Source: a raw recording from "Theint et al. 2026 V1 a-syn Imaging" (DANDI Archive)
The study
Lewy body dementias involve alpha-synuclein aggregates in cortical neurons and impaired visual perception. The authors inject primary visual cortex (V1) of Thy1-jRGECO1a mice with alpha-synuclein pre-formed fibrils, which seed aggregates, or a control solution, then image spontaneous and visually evoked activity through a cranial window over the following months.

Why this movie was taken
It is one of many recordings collected to compare activity between treatments and over time. Mouse 14, awake and head-fixed, faces a black screen 6 months after injection, with no grating stimulus. The file does not say which injection it received. Two-photon imaging of upper-layer V1; jRGECO1a brightens in neurons and their processes when they fire and does not report aggregates. Left: fluorescence, fixed contrast. Right: same field, dF/F against each pixel's 30th percentile in this clip, black 0% to white +60%, smoothed; faint flickering grain is photon noise. Pixels 1.1 µm. Clip 0-59.6 s, 150 frames 0.4 s apart, each averaging 4 raw frames (10 Hz), which blurs fast events; excerpt of a 3000-frame recording. Frames rigidly aligned; depth motion and bleaching uncorrected. Not chosen for content, so it may be uneventful.

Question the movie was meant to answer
Where, when and how often does spontaneous calcium activity occur in this field of V1?

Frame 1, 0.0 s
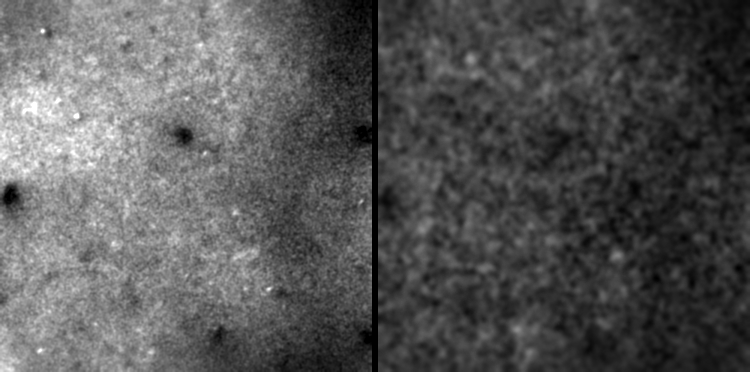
This is a patch of upper-layer V1 in an awake mouse, where most of the signal comes from neuropil: a mesh of axons, dendrites and spines too fine to resolve singly. Pyramidal neurons carrying jRGECO1a let calcium in through voltage-gated channels when they spike, and through NMDA receptors at active synapses, so the indicator brightens quickly and then fades, with a half-decay of about 110-180 ms in V1 cell bodies of such mice [PMC6181368]. With only a black screen to see, activity should come mainly from recurrent cortical circuits, thalamic drive and arousal. The experiment asks whether seeded alpha-synuclein, which in other work builds up in presynaptic terminals and cell bodies, changes that ongoing activity; the indicator cannot show aggregates, and this animal's injection is unknown.

The clip opens with the neuropil already raised, about 13% above its clip baseline across the whole field, so the mesh probably carries shared synaptic input although hardly any single element stands out. Fluorescence is diffuse, with no clearly outlined cell bodies, and the few round dark gaps are probably blood vessels cut in cross-section. The compact bright specks may be process cross-sections or indicator trapped in lysosomes, where jRGECO1a is known to collect [PMC4846379], and brightness alone does not make them active. One small spot above the central vessel's level stands out weakly; it could be a bouton or dendrite, but one frame cannot tell how long it stays active.

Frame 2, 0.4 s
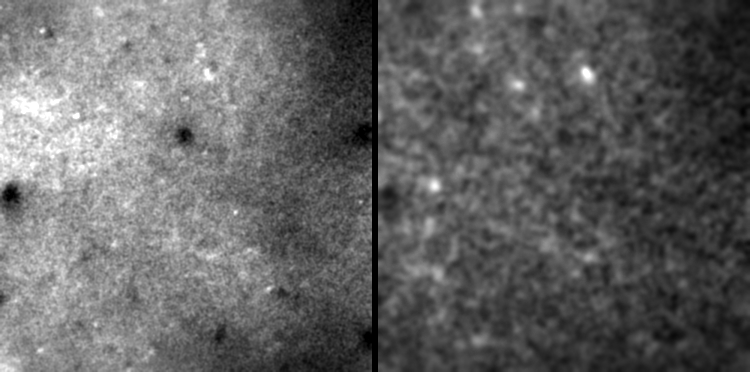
A few separate neuronal elements now light up while the shared neuropil signal climbs further, to about 18% above its clip baseline across the whole field. That combination suggests a brief population-wide rise in input, with a handful of dendrites or axons responding strongly enough to stand out. The strongest jRGECO1a rise sits above the central vessel, with weaker ones to its left, near the left-hand vessel and at the top edge; all reached this level within one 0.4 s step, fast enough for spike-driven calcium entry. Their compact shape fits apical dendrites of deeper pyramidal cells cut in cross-section, or clusters of spines or boutons, better than whole cell bodies. A faint thin line beside the strongest spot may be part of the same process, though it is barely above the grain.

The shared rise is somewhat larger on the side with brighter tissue. The weak spot noted earlier did not strengthen, so it was brief or noise. A decay over the next frames would favour calcium, though with this indicator's speed a short event could be gone within one step.

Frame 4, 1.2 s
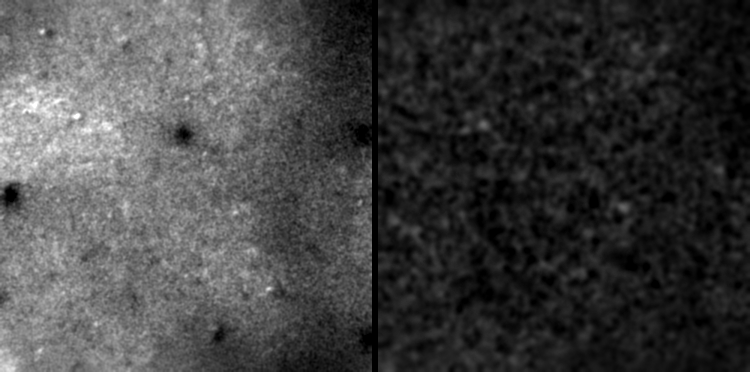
The active elements fall back and the surrounding neuropil drops with them, from about 14% above clip baseline at 0.8 s to 5% at 1.2 s. The strongest site, above the central vessel, is still bright at 0.8 s and close to its surroundings by 1.2 s; its left neighbour fades similarly. This fits calcium being pumped out and buffered after a brief burst of spikes or synaptic input. The site near the left-hand vessel vanishes within one step, while a few others appear only at 0.8 s, so these elements were not firing in strict unison.

The neuropil falls in every part of the field within that one 0.4 s step, which is fast but within reach of jRGECO1a, whose half-decay is well under 0.2 s in such mice [PMC6181368]. A shared drop in cortical or thalamic input, perhaps with a change in arousal, could do this; brain movement is possible too, but the resting texture of the tissue is still recognisably the same. Only a few weak spots remain.

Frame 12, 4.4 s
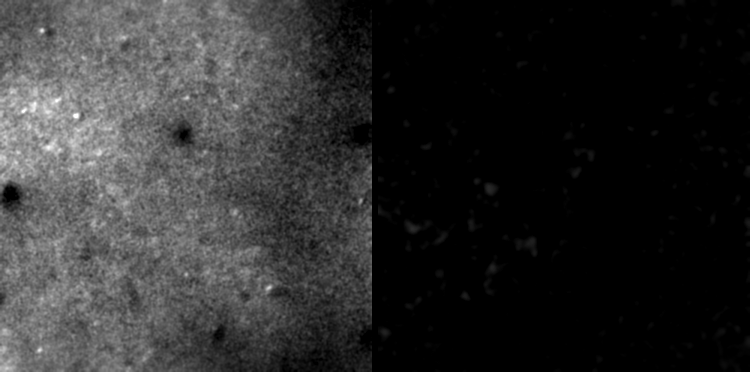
V1's neuropil holds a modest level for about two seconds, rises together at 3.6 s and then collapses over the next 0.8 s. At 2.4 s dF/F is briefly higher along the dimmer side of the tissue than on the brighter side, and the contrast is gone by 2.8 s, which could be a regional difference in input. At 3.6 s the whole field reaches about 10% above clip baseline; at 4.0 s it is at 3%, and by 4.4 s about 6% below, so the earlier level at 1.2 s was not the floor.

A few elements brighten on the way: one above the central vessel at 1.6-2.0 s, one above and to the right of the left-hand vessel with the 3.6 s rise, and one just right of that vessel at 4.0 s only, the same place that flashed at 0.4 s. Repeated brief calcium entry into one process would explain that.

The drop is nearly uniform, and the resting texture of the tissue hardly changes, which argues against a large move in depth. Withdrawal of shared input is a natural cause. The resting specks dim by roughly as much as the neuropil here, however, so a change in overall brightness, for example from blood absorbing light, cannot be excluded for this low.

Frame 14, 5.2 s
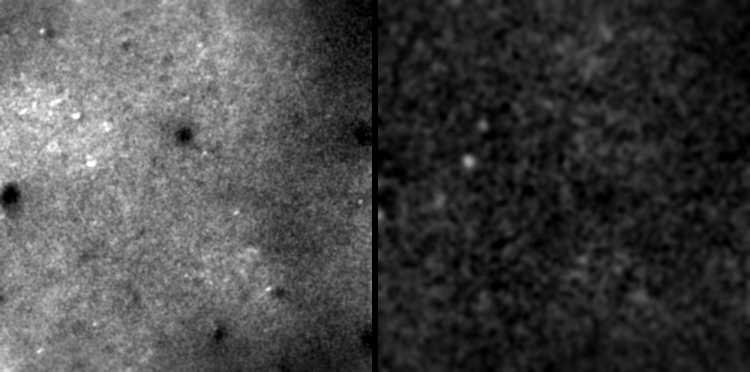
V1's neuropil signal returns over about 0.8 s, slowly at first and then across the whole field. At 4.8 s dF/F is only partly restored, mainly toward the dimmer side and lower edge, and by 5.2 s it is about 7% above clip baseline nearly everywhere. Renewed synaptic input shared across the patch would do this; in other work V1 neuropil fluctuates coherently over at least 200 µm [PMC5519560]. A recovery of overall brightness could contribute, since the resting specks were dim during the low as well.

Two compact elements stand out between the left-hand and central vessels, the lower one clearly stronger. Both are bright in raw fluorescence and rose within the last step, while a neighbouring speck shows no dF/F rise. This difference hints at local calcium entry, perhaps in dendrites or bouton clusters. A decay with the surrounding texture steady would favour firing.

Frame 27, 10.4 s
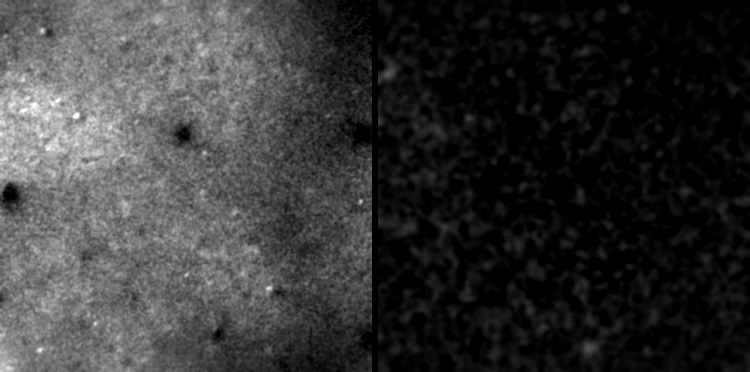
V1 runs through two shared rises in neuropil signal, each with its own set of active elements, before going quiet. Neuropil dF/F climbs to about 9-10% across the field between 6.0 and 6.8 s and falls to 2% by 8.0 s. At 8.4 s it jumps back to about 8%, most in the upper tissue on the brighter side, then fades unevenly to near zero by 10.4 s. Seconds-long bouts of stronger synaptic input, perhaps from arousal, could drive this.

The compact elements take turns. The lower of the 5.2 s pair is weaker at 5.6 s and nearly gone by 6.0 s beside a steady neighbour, which favours calcium decay. By 6.8 s three others stand out above and to the left of the central vessel. At 8.4 s at least four brighten together in the brighter tissue and left of the central vessel, and some are still weakly raised at 8.8 s; at 9.2 s a single one stands out above the central vessel. Probably different dendrites or bouton clusters fire briefly, loosely grouped by the shared input.

At 10.4 s only a faint site beside the lower vessel and one near the tissue's left edge remain.

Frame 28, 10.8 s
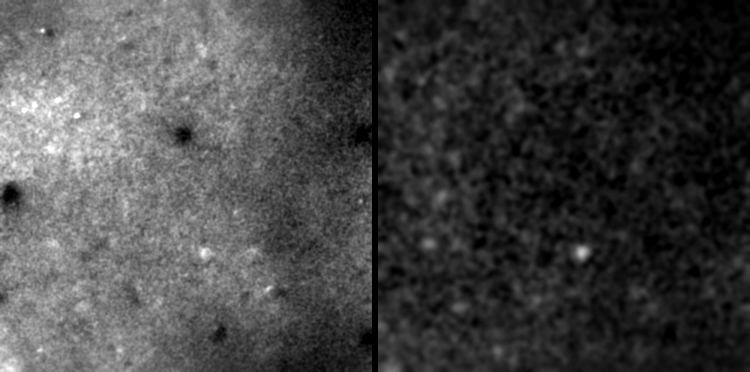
One neuronal element between the central and lower vessels brightens sharply within this single 0.4 s step, the strongest local rise since the quiet moment at 10.4 s. It had no distinct counterpart in fluorescence at 10.4 s and is now a compact bright spot, fast enough for calcium entering a dendrite or bouton cluster during a brief burst of spikes or synaptic input. Weaker spots appear below and to the right of the left-hand vessel, and neuropil dF/F lifts to about 6%, mostly on the brighter-tissue side, so local input may have risen there too.

Some resting specks look different from the last frame, but the tissue texture as a whole keeps its usual pattern, so a change of plane is not the simplest reading. Calcium entry into the bright element is more likely, and a decay at the same site would support it. The two faint sites at 10.4 s did not persist, so they were either noise or very brief activity.

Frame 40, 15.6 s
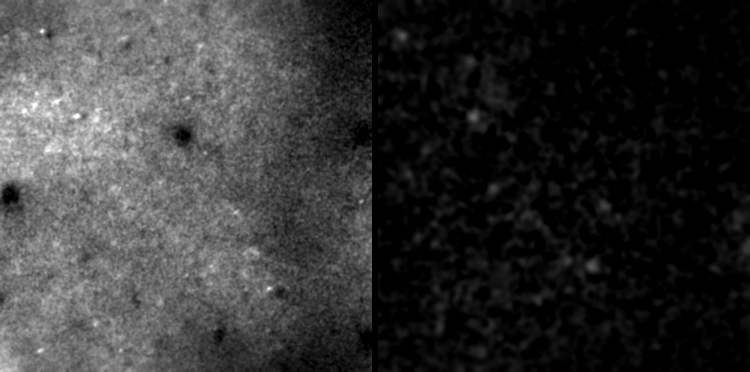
V1 activity stays sparse and mostly brief, with several neuronal elements coming back at the same place. The strong site from 10.8 s falls to a third at 11.2 s and is gone by 11.6 s, a plausible calcium decay. Two other elements brighten meanwhile, one in the dimmer tissue above and to the right of the central vessel at 11.2-11.6 s and one left of that vessel at 11.6 s. The latter weakens, is gone by 12.4 s, then flashes again at 12.8 s and 14.4 s, as one dendrite or bouton cluster firing repeatedly would.

Neuropil dF/F rises to about 8% across the field at 12.4-12.8 s, when elements also brighten in the lower tissue, then wanes. By 14.8 s it is lower near the left-hand vessel than in the dimmer tissue. At 15.2 s the whole field jumps to about 10%, with a strong element left of the central vessel, beside the one that repeated. One step later the neuropil has fallen back to its clip baseline, an 11-point loss in 0.4 s, and that element is only weakly visible. So quick a collapse suits an abrupt end to shared input read by a fast indicator; the tissue texture stays the same, which makes a depth shift a weaker explanation.

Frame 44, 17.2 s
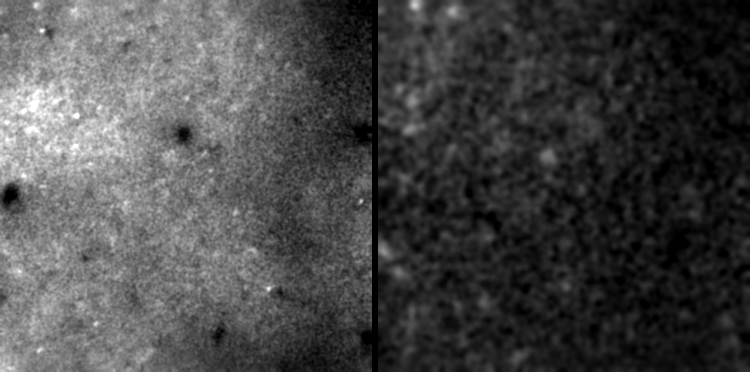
V1's shared neuropil signal bottoms out and then rebounds, much as around 4.4 s. dF/F falls below the clip baseline almost everywhere at 16.0 s, about 8% under it, stays there at 16.4 s, then partly recovers by 16.8 s. By 17.2 s it is about 7% above baseline, most on the brighter-tissue side. This time the resting specks keep their brightness through the low, and the tissue texture is no different from other moments. Blood absorption or a change in illumination would dim specks and neuropil alike, and a depth move would change the texture, so a real loss of neuropil calcium, from a pause and return of shared cortical input, is now the better reading.

Several compact elements stand out at 17.2 s: near the top edge, above and below the left-hand vessel, and just below the central vessel. The last is a soft patch in fluorescence too, possibly a dendrite or a local cluster of active processes. Most were indistinct at 16.8 s, so calcium could have entered within one step, as input returned.

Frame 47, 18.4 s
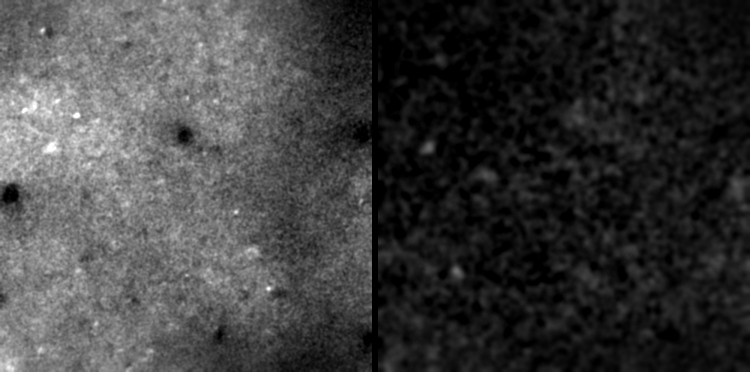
A neuronal element above and to the right of the left-hand vessel probably fires a short burst, giving the clearest calcium transient so far. Its jRGECO1a signal jumps within one step at 17.6 s, then weakens at the same site at 18.0 and 18.4 s. That course fits spike-driven or strong synaptic calcium entry followed by buffering and extrusion, probably in a dendrite or bouton cluster. A resting speck just above it stays clear throughout, which supports calcium over refocusing, though this element is still bright in fluorescence at 18.4 s.

A second element higher up peaks with it and is much weaker by 18.0 s, when others brighten nearer the top edge and left of the central vessel. The elements listed at 17.2 s mostly faded within one step, which this fast indicator allows for short events.

Neuropil dF/F rises broadly at 17.6 s, then drops by 18.4 s, most in the brighter tissue, where shared input probably waned first.

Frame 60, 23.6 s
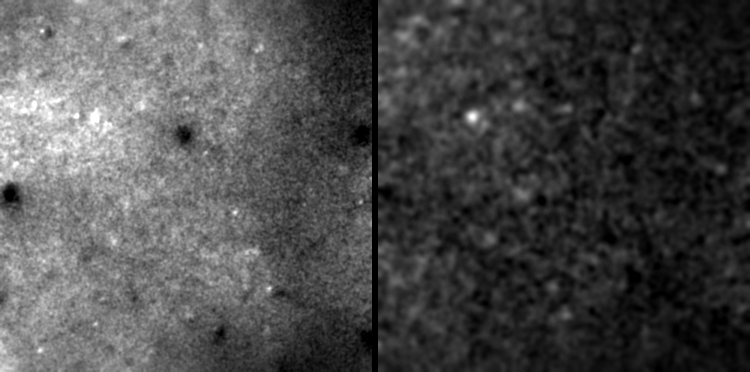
V1's neuropil idles at a low, gently fluctuating level for about four seconds while single elements still fire, then shows the field-wide drop and rebound again. The element that fired at 17.6 s is gone by 19.2 s in both dF/F and fluorescence, while the resting speck above it stays clear, which strengthens the reading of a calcium transient that was cleared. Others follow one at a time: one in the dimmer tissue at 18.8 s, at a place that was bright at 11.2-11.6 s, a clear one above the central vessel at 20.4 s, one near the resting speck of the brighter tissue at 21.2-21.6 s, and one near the lower edge at 22.0 s. Neuropil is then raised mainly in the upper half.

At 22.8 s nearly all neuropil drops about 5% below baseline in one step, and by 23.6 s it has rebounded to 9% above, most in the brighter tissue. The resting specks do not dim in this low, so it looks like a loss of neuropil calcium, as when shared input pauses; arousal could set its timing, but nothing here reports arousal.

With the rebound, a compact element between the left-hand and central vessels, faint at 23.2 s, becomes the strongest site of this interval, probably a dendrite or bouton cluster taking in calcium. The same place was active at 15.2 s.

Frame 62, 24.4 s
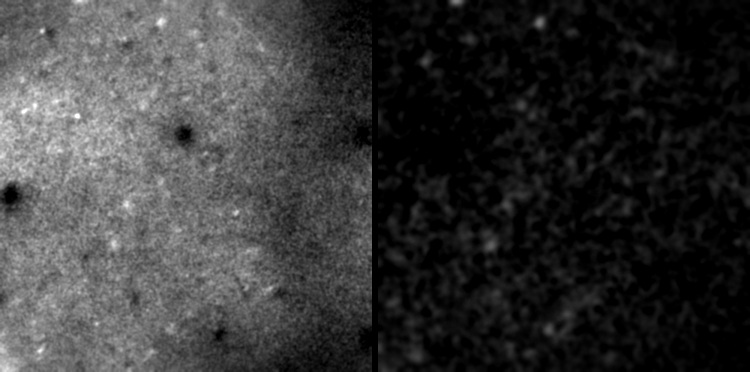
V1's rebound is short-lived: shared neuropil signal weakens at 24.0 s and is back near its clip baseline by 24.4 s, lowest in the brighter tissue above the left-hand vessel. Less synaptic input, withdrawn unevenly, could produce this, and the tissue texture gives no sign of a new plane.

The strong element at 23.6 s fades rather than switching off. It was already faintly raised at 23.2 s, is down to about a third at 24.0 s and is gone at 24.4 s. Rise, peak and decay at one fixed place fit a brief calcium transient in a dendrite or bouton cluster.

Two compact elements near the top edge stand out against the falling neuropil. The one at the edge was already weakly raised at 23.6 s, while the other becomes distinct only at 24.4 s, in fluorescence too. The second is probably an active dendrite or bouton cluster; the first is too near the border to judge, since small sideways movements can bring structures in there.

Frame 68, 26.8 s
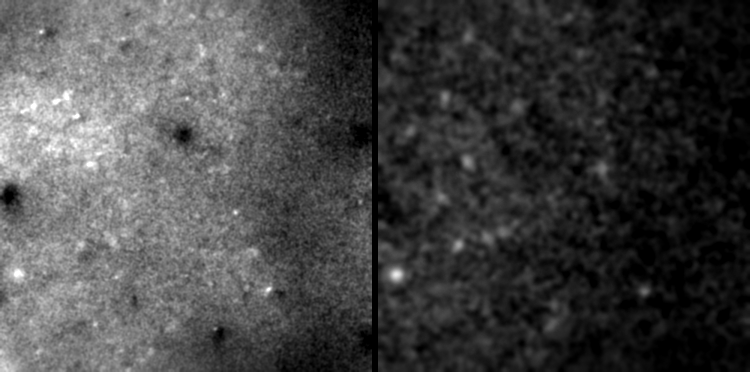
V1's shared neuropil signal stays low for longer than in any earlier trough, then rebounds. The trough is shallow, at or up to 2% below the clip baseline from 24.8 to 26.0 s; it lifts broadly to about 6% within one step at 26.4 s, and by 26.8 s is raised mainly in the brighter tissue. Reduced, then renewed, synaptic input is the simplest cause, as the resting specks do not dim during the trough.

Single elements still brighten during the low. The two at 24.4 s fade over the next steps, while another at the top edge is bright at 24.8 and 25.2 s. One left of the lower vessel rises at 26.0 s, before the rebound, and persists at 26.4 s, so it is unlikely to be a by-product of the shared signal. These may be dendrites or bouton clusters driven by their own inputs.

With the rebound, an element above the left-hand vessel flashes at 26.4 s only. By 26.8 s a stronger one appears below that vessel, plus a short row of weak spots, perhaps one process; decay would favour calcium.

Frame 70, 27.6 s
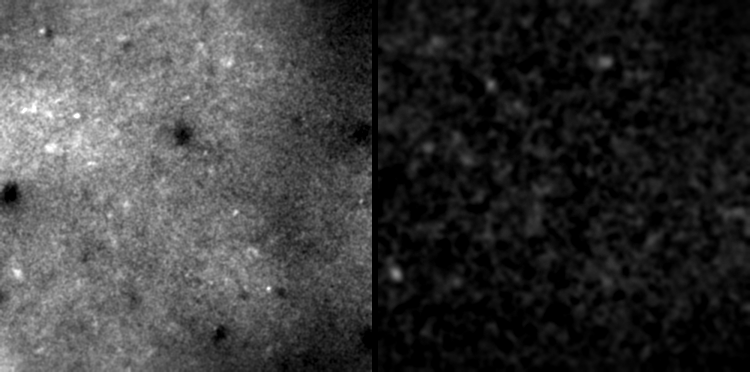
A neuronal element below the left-hand vessel probably fires and then clears its calcium. Its jRGECO1a signal, which appeared at 26.8 s, holds at 27.2 s and weakens at 27.6 s, though it remains visible in fluorescence. Much of the last loss is shared with the falling neuropil, so the clearance has only begun. An element above and to the right of that vessel follows a similar path one step later, bright at 27.2 s and fainter at 27.6 s.

The strongest rise, between the left-hand and central vessels, is already visible at 26.8 s, peaks at 27.2 s and is mostly gone at 27.6 s. It lies where the lower element of the 5.2 s pair was, so one dendrite or bouton cluster has probably fired twice. The row of weak spots is gone by 27.2 s and lends no support to a single process.

Neuropil dF/F stays raised near 6%, then falls broadly to about 2% by 27.6 s, as expected if the shared input is waning again.

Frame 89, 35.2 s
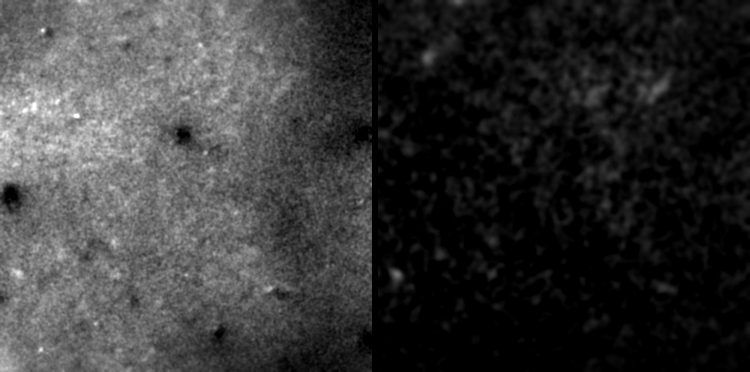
V1's shared neuropil signal swings through two deep lows, and isolated neuronal elements brighten before, between and after them. At 28.0 s at least five elements flash together in the tissue between the central and lower vessels and near the dimmer side, with neuropil still raised. dF/F then falls to about 6% below the clip baseline by 30.0 s, lifts to about 2% above at 31.2 s, plunges within one step to 12% below at 32.8 s, and climbs back only slowly, reaching baseline by about 34.4-35.2 s, mostly in the upper half. The resting specks keep their brightness in both lows and the tissue texture is unchanged. Absorption by blood or a change of illumination would have dimmed them too, so loss of neuropil calcium, probably from withdrawal of shared synaptic input, is the better explanation.

Some sites recur. One in the dimmer tissue, above and right of the central vessel, is raised at 28.8 and 34.0 s, where it had also been bright at 11.2-11.6 and 18.8 s. The element below the left-hand vessel brightens at 33.6 s, while the field is still low, and again at 35.2 s. The site between the left-hand and central vessels that fired at 27.2 s also returns at 33.6 s. Repeated firing of the same dendrites or bouton clusters is likely. The elongated patch now in the dimmer tissue may be an active process.

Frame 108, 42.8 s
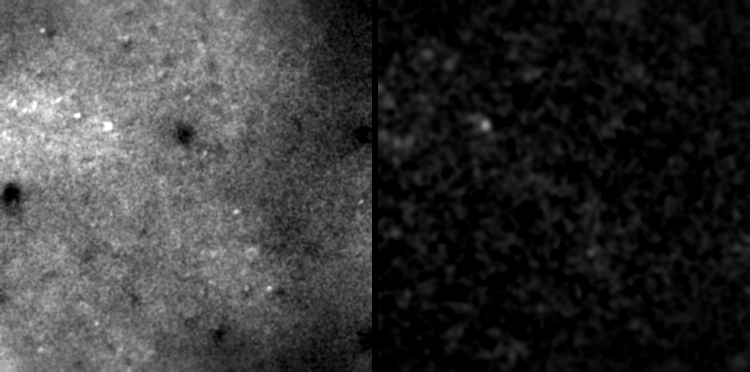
One neuronal element left of the lower vessel stays active for about four seconds, straight through a deep low in V1's shared signal. It flashes at 36.0 s, remains brighter than its surroundings while almost no tissue exceeds the clip baseline, strengthens from 38.0 s to a peak at 38.8 s, and has faded by 40.4-40.8 s. The same place was active at 26.0-26.4 s. A train of bursts in one dendrite or bouton cluster would outlast a single indicator decay in this way, and it continues while the rest of the network appears to lose input.

The low deepens over two steps to 12% below baseline at 36.8 s, about as deep as at 32.8 s. The resting specks dim somewhat too, so part of this low could be blood absorption or brightness. Recovery shows first along the lower edge at 37.6 s and is field-wide by 38.0 s.

Other elements then take turns. One above and to the right of the left-hand vessel, where the 17.6 s transient was, is bright at 39.2 s and weakens over the next seconds beside a steady speck. One just above that speck is very bright at 40.8 s, weaker at 41.2 s, bright again at 41.6 s and gone by 42.4 s, two bursts less than a second apart. By 42.8 s a new one stands out left of the central vessel.

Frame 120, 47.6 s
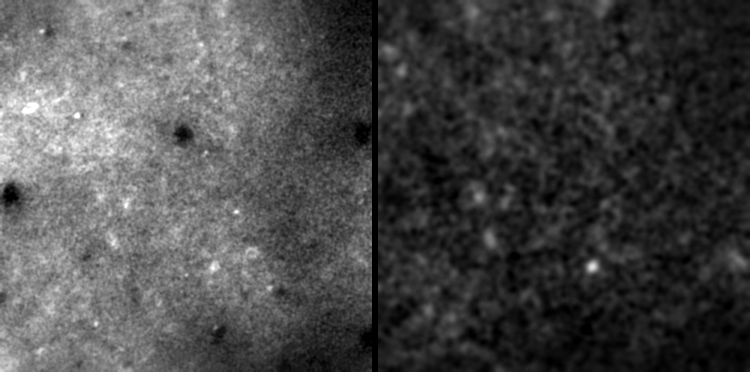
V1's shared neuropil signal dips sharply, then rebounds across the whole field with fresh local activity. The element left of the central vessel at 42.8 s is weaker at 43.2 s and gone by 43.6 s in dF/F and fluorescence, while the resting speck beside it stays sharp, so a brief calcium transient in a dendrite or bouton cluster is likely. A weaker site below it follows at 43.6 s, and a stronger one in the lower tissue at 44.0 s, for one step only.

Neuropil hovers near baseline until 45.2 s, then drops to about 7% below it at 45.6 s and is still low at 46.0 s. At 46.8 s the dimmer tissue has recovered while the brighter side stays below baseline; by 47.6 s both are raised to about 8%. Synaptic input may have returned regionally, as a travelling wave would do, but brain tilt could give the same asymmetry.

As the rebound begins, one element above the lower vessel brightens strongly at 47.2 s, from nothing one step earlier, and holds at 47.6 s. It lies where one of the 28.0 s elements was. Weaker ones below and to the right of the left-hand vessel join at 47.6 s. All are bright in fluorescence too. The strong element's two-step course already looks like sustained calcium entry, and its decay is still to come.

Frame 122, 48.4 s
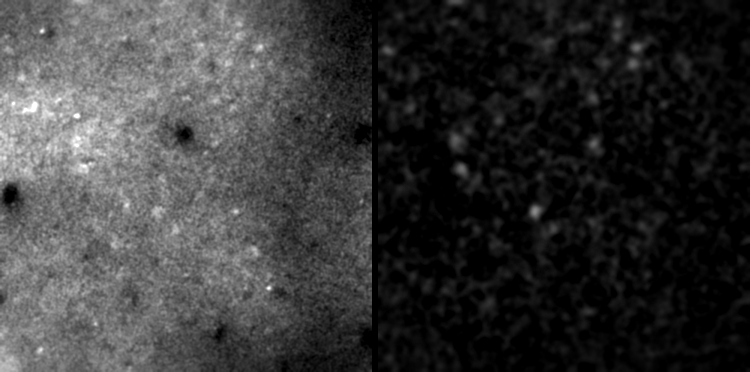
The strong element above the lower vessel now clears its calcium. Bright at 47.2 and 47.6 s, it falls to less than half at 48.0 s, even as the neuropil around it is still rising, and is back to its surroundings by 48.4 s. A rapid onset, a short plateau and a decay against the shared trend make this one of the most convincing transients, probably a brief burst in a dendrite or bouton cluster. The weaker elements of 47.6 s vanish within one step, as short events can with this indicator.

Shared neuropil signal climbs to about 12% above baseline at 48.0 s, most in the upper half, its highest since the first second of the clip. At 48.4 s it is back near baseline everywhere. An 11-point loss in 0.4 s is compatible with input stopping abruptly, since the half-decay measured in such mice leaves time for most of the signal to clear [PMC6181368].

Another set of elements flashes at 48.0 s only, at the peak of the shared rise. One between the left-hand and central vessels behaves differently: weak at 48.0 s, it stands out more at 48.4 s as neuropil falls, perhaps another dendrite or bouton cluster taking in calcium. Two others, closer to the left-hand vessel, are bright at 48.4 s.

